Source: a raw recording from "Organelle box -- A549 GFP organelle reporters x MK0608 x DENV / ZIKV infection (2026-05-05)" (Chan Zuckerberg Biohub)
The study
Live human A549 lung adenocarcinoma cells, each well carrying one GFP organelle marker and one mCherry virus reporter, are filmed with or without dengue (DENV) or Zika virus, in MK-0608 (an inhibitor of viral genome replication) or its solvent DMSO.

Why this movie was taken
It is one of 16 fields of well C3, uninfected with 30 µM MK-0608; uninfected DMSO fields (well C2) are the comparison. Top left: GFP-TOMM20 (mitochondrial outer membrane), maximum projection that may not span the cells' whole depth. Top right: label-free phase, one plane. Bottom left: mCherry pAL40, a DENV infection sensor; from general knowledge, such sensors are anchored in the endoplasmic reticulum and move into the nucleus when cut by the viral protease. Bottom right: merge, GFP green, mCherry magenta. Spinning-disk confocal, 0.353 µm per pixel. Only 4 frames, at 0, 6, 12 and 18 h after the first; drug timing is not given. Cells can move, divide or detach unseen between frames. Fluorescence is shown with gamma 0.7 and fixed contrast, and the brightest parts can saturate; bleaching, drift and focus are uncorrected. Fields of one well may overlap and are not independent replicates. The field was not chosen for what it shows.

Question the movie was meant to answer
Without virus but with the drug, do the mitochondria, the sensor signal and the cells change over 18 h, and if so how?

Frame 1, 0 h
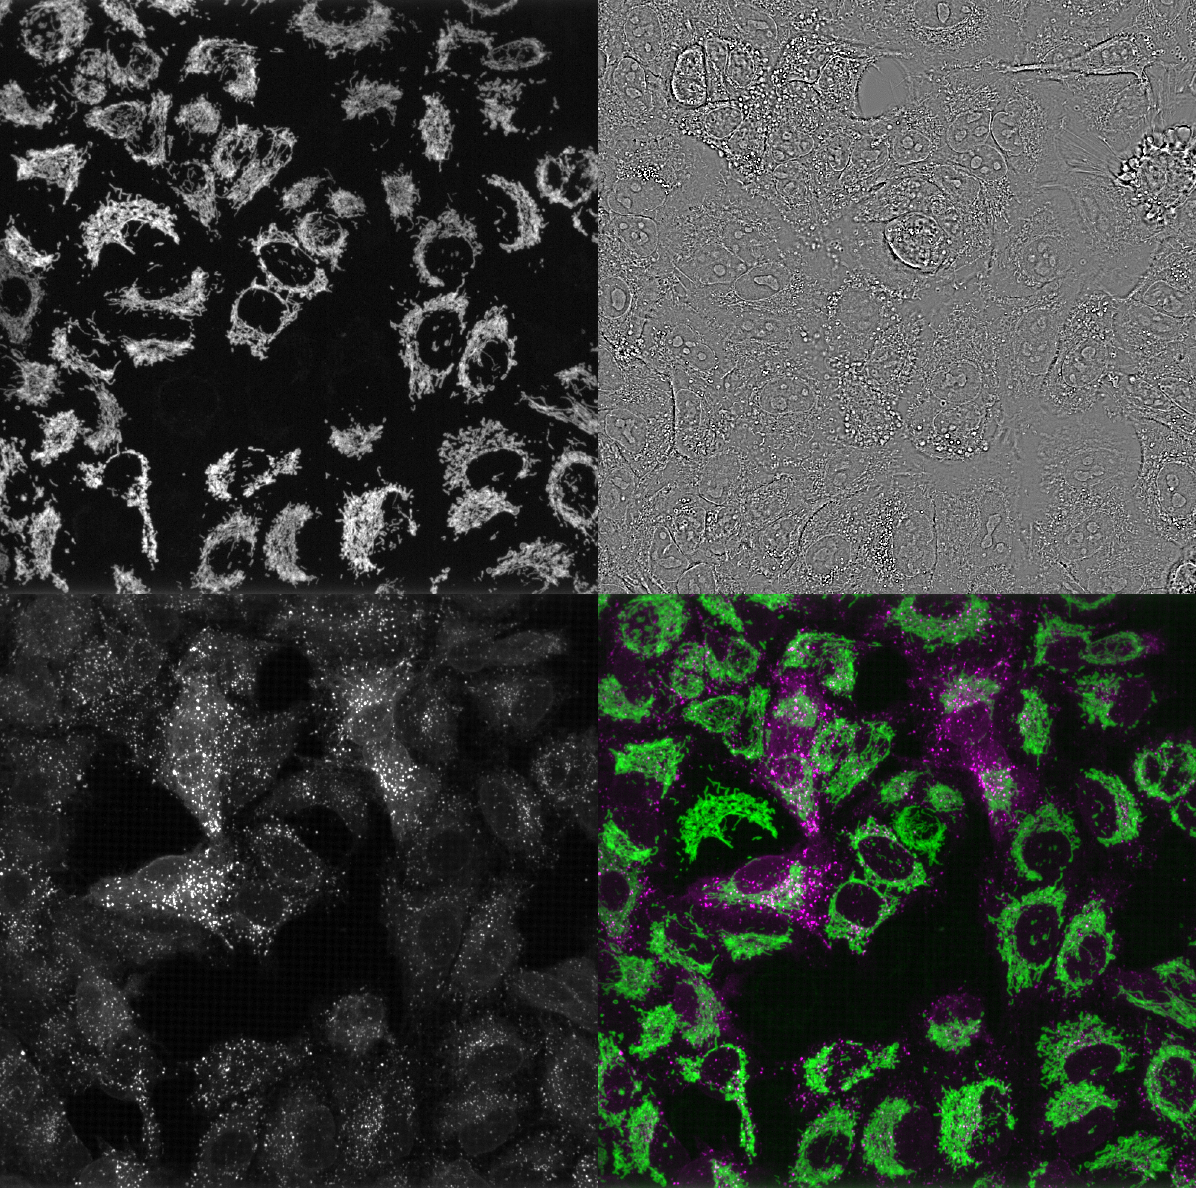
These A549 cells are an uninfected drug control, testing whether MK-0608 alone disturbs the host. The drug is a nucleoside analogue whose triphosphate inhibits viral RNA polymerases [PMC4862633]. Mitochondria are a sensible place to look for side effects, because related 2'-C-methyl nucleotides are also used by mitochondrial RNA polymerase and block it in vitro [PMC3499576]. TOMM20 belongs to the import complex of the outer membrane, so it reports mitochondrial shape and position, not membrane potential or respiration.

At 0 h most labelled cells keep dense, thread-like mitochondria around the nucleus, often gathered into a crescent on one side, with a few short pieces toward the edge. They show no general swelling or fragmentation into spheres. With no viral protease present, the sensor should stay uncut, and nuclei indeed carry only about 0.7 times the signal of the cytoplasm around them. The sensor is diffuse plus bright cytoplasmic puncta, perhaps lysosomes holding mCherry, which resists acid quenching [PMC3931630], and its level varies greatly between cells. Phase shows cells with nuclei where both reporters are nearly dark, so those gaps are mostly weak expressers, not bare substrate.

The layer is nearly continuous and mostly spread. Near the centre a compact rounded cell has TOMM20 but almost no sensor, which makes it a recognisable landmark. Several upper-left cells are loaded with coarse vesicles around another compact cell, and a granular cell at the field edge has pulled in, leaving retraction fibres; vehicle-treated cells contain similar vesicle-filled cells, so this is not a drug signature. Since drug timing is unknown, this may not be an untreated baseline.

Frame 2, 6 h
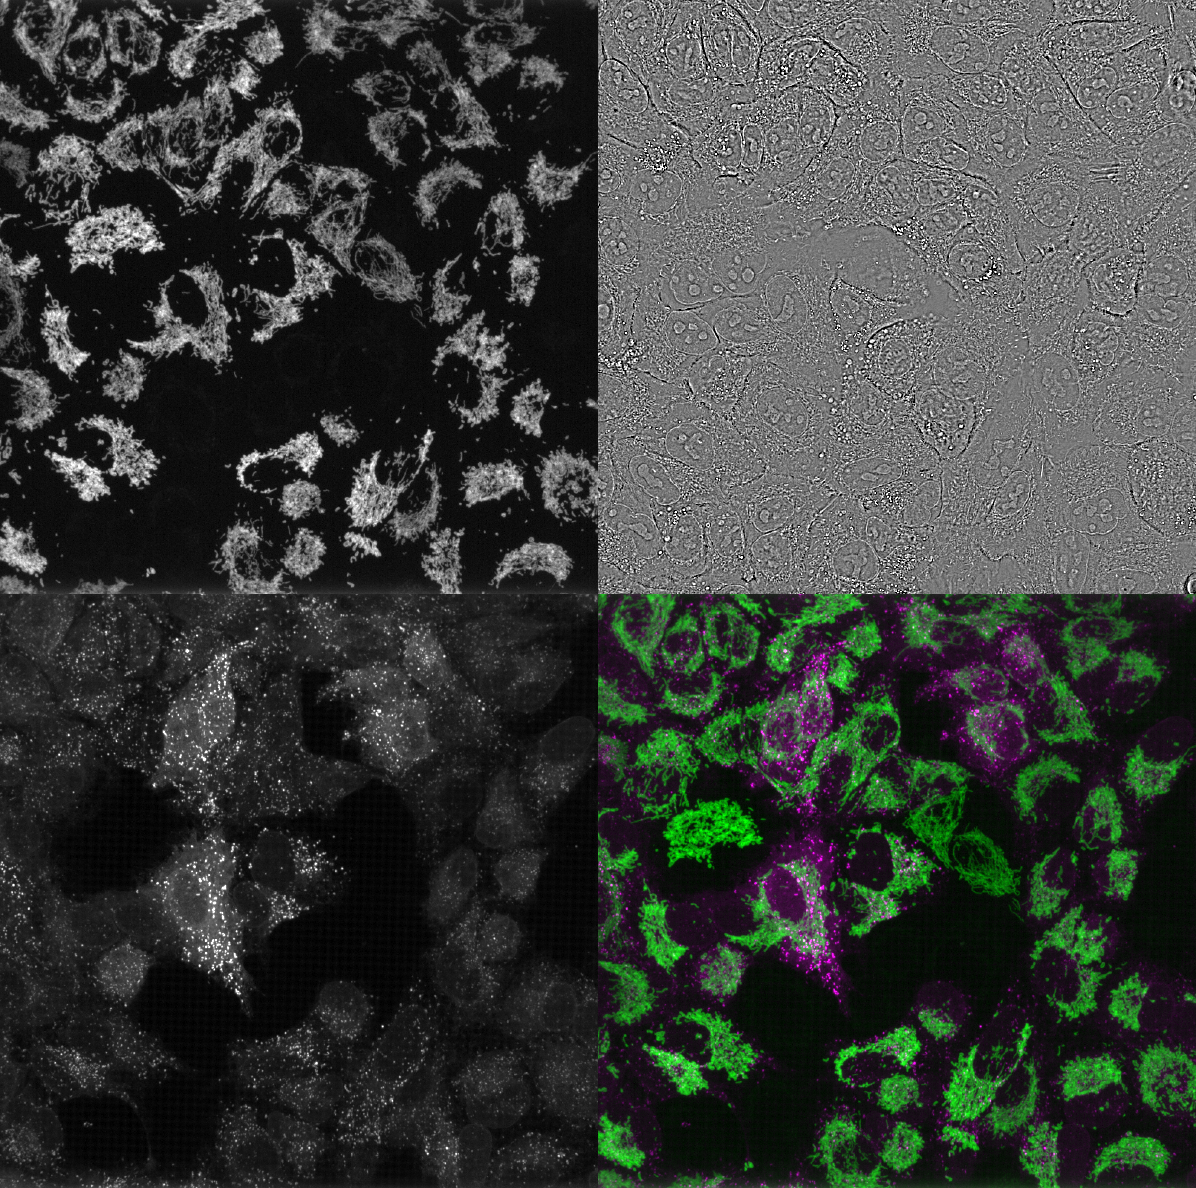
The layer stays alive and motile, and nothing resembles a drug-induced collapse of the mitochondria. The cells have rearranged so much that most cannot be matched across six hours. The small gap near the top is now covered by neighbours, and the strongest sensor-expressing cell near the centre, if the same one, has changed from a sideways to a lengthwise shape.

The compact rounded cell near the centre has probably divided. It was the only TOMM20-positive cell there lacking the sensor; now two spread cells with fine, dim TOMM20 filaments and no sensor lie side by side at and next to its site. The division itself fell between frames. The retracted granular cell has also left its place, by respreading or detaching; a spread, labelled cell now lies there.

TOMM20 still marks threads and short rods around nuclei. Several upper-centre cells carry long, fine filaments, while others, especially lower in the field, hold stubbier, crowded mitochondria that are less aligned than at 0 h. This mix suggests varied spreading and fusion–fission balance rather than one shared response.

The sensor shows no general nuclear build-up, as expected without viral protease. Its bright puncta are already about a third fewer, while the diffuse signal is unchanged. The punctate store is therefore shrinking or dimming faster than the rest of the sensor, probably through lysosomal turnover or dilution, although bleaching of an unreplenished pool is possible.

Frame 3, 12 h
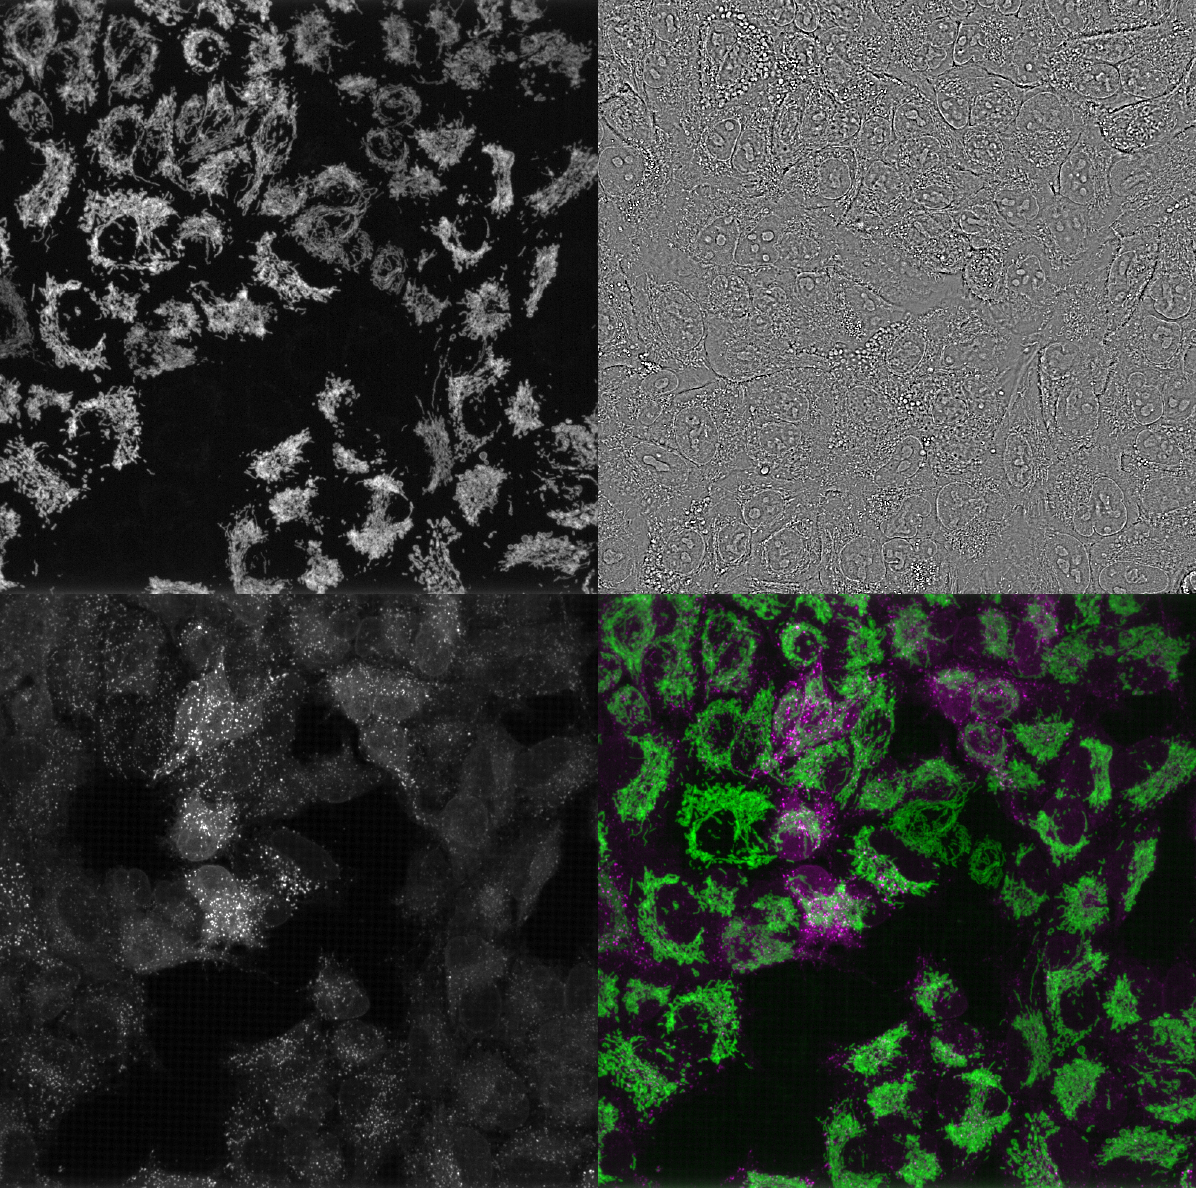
The layer keeps rearranging and filling in without visible mass death, so 12 h of recorded exposure has not broken it down. In phase, cells have spread over or crowded into much of the smooth central area, leaving a smaller patch. Where one strong sensor expresser lay left of centre at 6 h, two smaller bright cells now sit next to each other. They are probably its daughters, though a bright neighbour could have moved in.

Mitochondria remain perinuclear and varied. Several upper cells keep long TOMM20 filaments, while some lower and left-hand cells show distinct short rods and small rings. Averaged over the field, filament alignment is the same as at 6 h, so these cells are local variation rather than a new shift toward fission, and vehicle-treated fields hold the same mixture.

Right of centre, one of the two sensor-negative cells has contracted from a spread shape with sweeping filaments to a compact one with curled mitochondria. Its partner's site now holds a broader, partly double network, so another sensor-free cell may have joined or arisen. An upper-left cell is packed with coarse vesicles, as its neighbours there were at the start, so this is not a new stress response.

The sensor shows no general nuclear build-up, as expected for uncut reporter. Its bright puncta have fallen by about another third since 6 h while the diffuse signal holds steady, which continues the loss of the punctate store.

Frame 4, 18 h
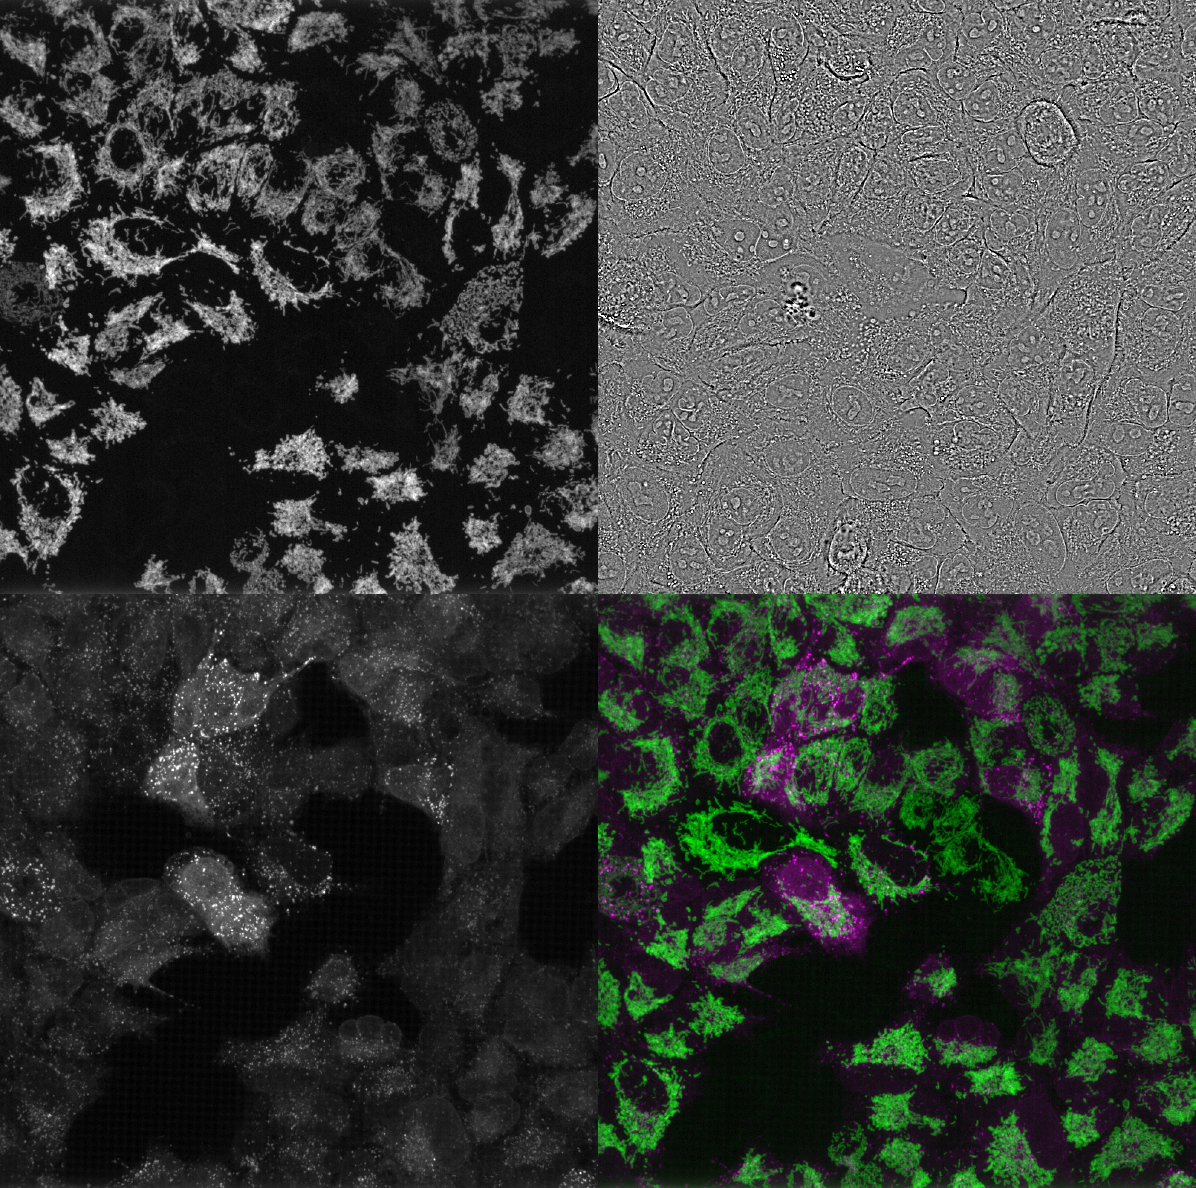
Over the last six hours the cells keep migrating, and 18 h of recorded time still brings no general collapse of mitochondria or cell layer. Mitochondrial form stays varied: upper cells keep TOMM20 threads around the nucleus, while many lower cells hold short rods. Filament alignment is only slightly lower than at the start, and vehicle-treated fields drift the same way, so crowding or time in culture is a likelier cause than the drug. Right of centre, a broad cell fills much of its cytoplasm with separate short mitochondria where a compact cluster lay before, through respreading or replacement.

Toward the upper right, a cell has rounded and lost its visible nuclear outline and nucleoli; its mitochondria scatter in an oval around a small zone free of both markers. It is probably in mitosis, though chromosomes are not labelled. A second cell at the lower edge has rounded around a refractile bar, either a chromosome plate or a condensing, dying cell. The sensor-negative group right of centre now comprises about four spread cells, consistent with further division or arrival of neighbours. Dark, refractile blebs over the central strong sensor expresser look like a dying cell or debris, but they are isolated. The probable daughter pair has apparently separated.

The sensor's bright puncta are now little more than a third as many as at 0 h, while its diffuse signal is unchanged. Nuclei stand out less against the cytoplasm mainly because the cytoplasm has dimmed; their own signal has not risen. Haze over some nuclei, including one with several lobes low in the field, is therefore probably projection or expression level rather than cleavage.

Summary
A549 cells keep rearranging their mitochondria, presumably by fusion, fission and transport along the cytoskeleton, as they crawl, spread and probably divide. MK-0608 targets viral RNA polymerases, so uninfected cells test whether it also disturbs the host. At 0 h most TOMM20-positive cells hold thread-like mitochondria around or beside the nucleus. By 6 h few cells can be matched, but a rounded cell lacking the sensor has apparently been succeeded by two sensor-free cells with fine filaments, probably its daughters. At 12 h two strong sensor expressers sit where one lay, again perhaps daughters. At 18 h threads and rods still coexist without general fragmentation; one cell is probably in mitosis, another has rounded to divide or die, and isolated dark blebs suggest local death or debris. The layer persists and fills in. The sensor stays out of nuclei overall, as expected without viral protease, but its bright cytoplasmic puncta decline steadily while the diffuse signal does not.

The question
The movie answers this partly. The cells move, change shape and probably divide, and neither the layer nor the mitochondrial network collapses. Mitochondrial threads become slightly less aligned, mostly by 6 h, but three vehicle fields show a similar drift by 18 h. The clearest change is in the sensor: bright puncta fall by about 63% over 18 h while the diffuse signal stays level. Spot width does not grow, so defocus is unlikely, and uniform bleaching would have dimmed both pools. Bright puncta also fall in three vehicle fields (by about 20–65%) and in two other drug fields (by about 50%), so the drug is not needed for it; lysosomal turnover, dilution by growth or bleaching of an unrenewed pool could explain it. Nuclear signal does not rise. A small drug effect cannot be excluded: each condition is one well, the vehicle fields start sparser, drug timing is unknown and most cells cannot be tracked. TOMM20 shape also cannot exclude altered respiration or mitochondrial transcription.

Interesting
1. The sensor's puncta fade while its diffuse pool holds, with or without drug. This could be a lysosomal mCherry store left from earlier handling and slowly cleared. Confidence in the decline is high, in its cause low. Test with a lysosome dye, a protein-synthesis or lysosome inhibitor, and an illumination-only control. Because the loss makes nuclei look relatively brighter (nuclear-to-cytoplasmic ratio about 0.7 at 0 h, 0.9 at 18 h) without any nuclear gain, ratio-based infection scoring could drift upward in uninfected cells.

2. Neighbouring cells keep strikingly different mitochondrial forms, from long curved filaments (6 h, right of centre) to scattered short pieces (18 h, further to the right). The two fine-filament cells at 6 h are probable sisters, so form may follow lineage or recent division; spreading or TOMM20 expression could also set it. Confidence in the diversity is high, in any cause low. Test by frequent imaging with a cell-cycle reporter and endogenous TOMM20 staining.

3. A sensor-positive outline low in the field has several rimmed lobes at 18 h, and another cell at the left looks similar at 12 h. These could be lobed nuclei after faulty division, or overlapping cells. Lobed or multiple nuclei also occur in a vehicle field, so they are probably a trait of this line rather than of the drug. Confidence in the lobed outlines is moderate. Test with DNA and lamin staining, counting such nuclei in drug and DMSO wells.

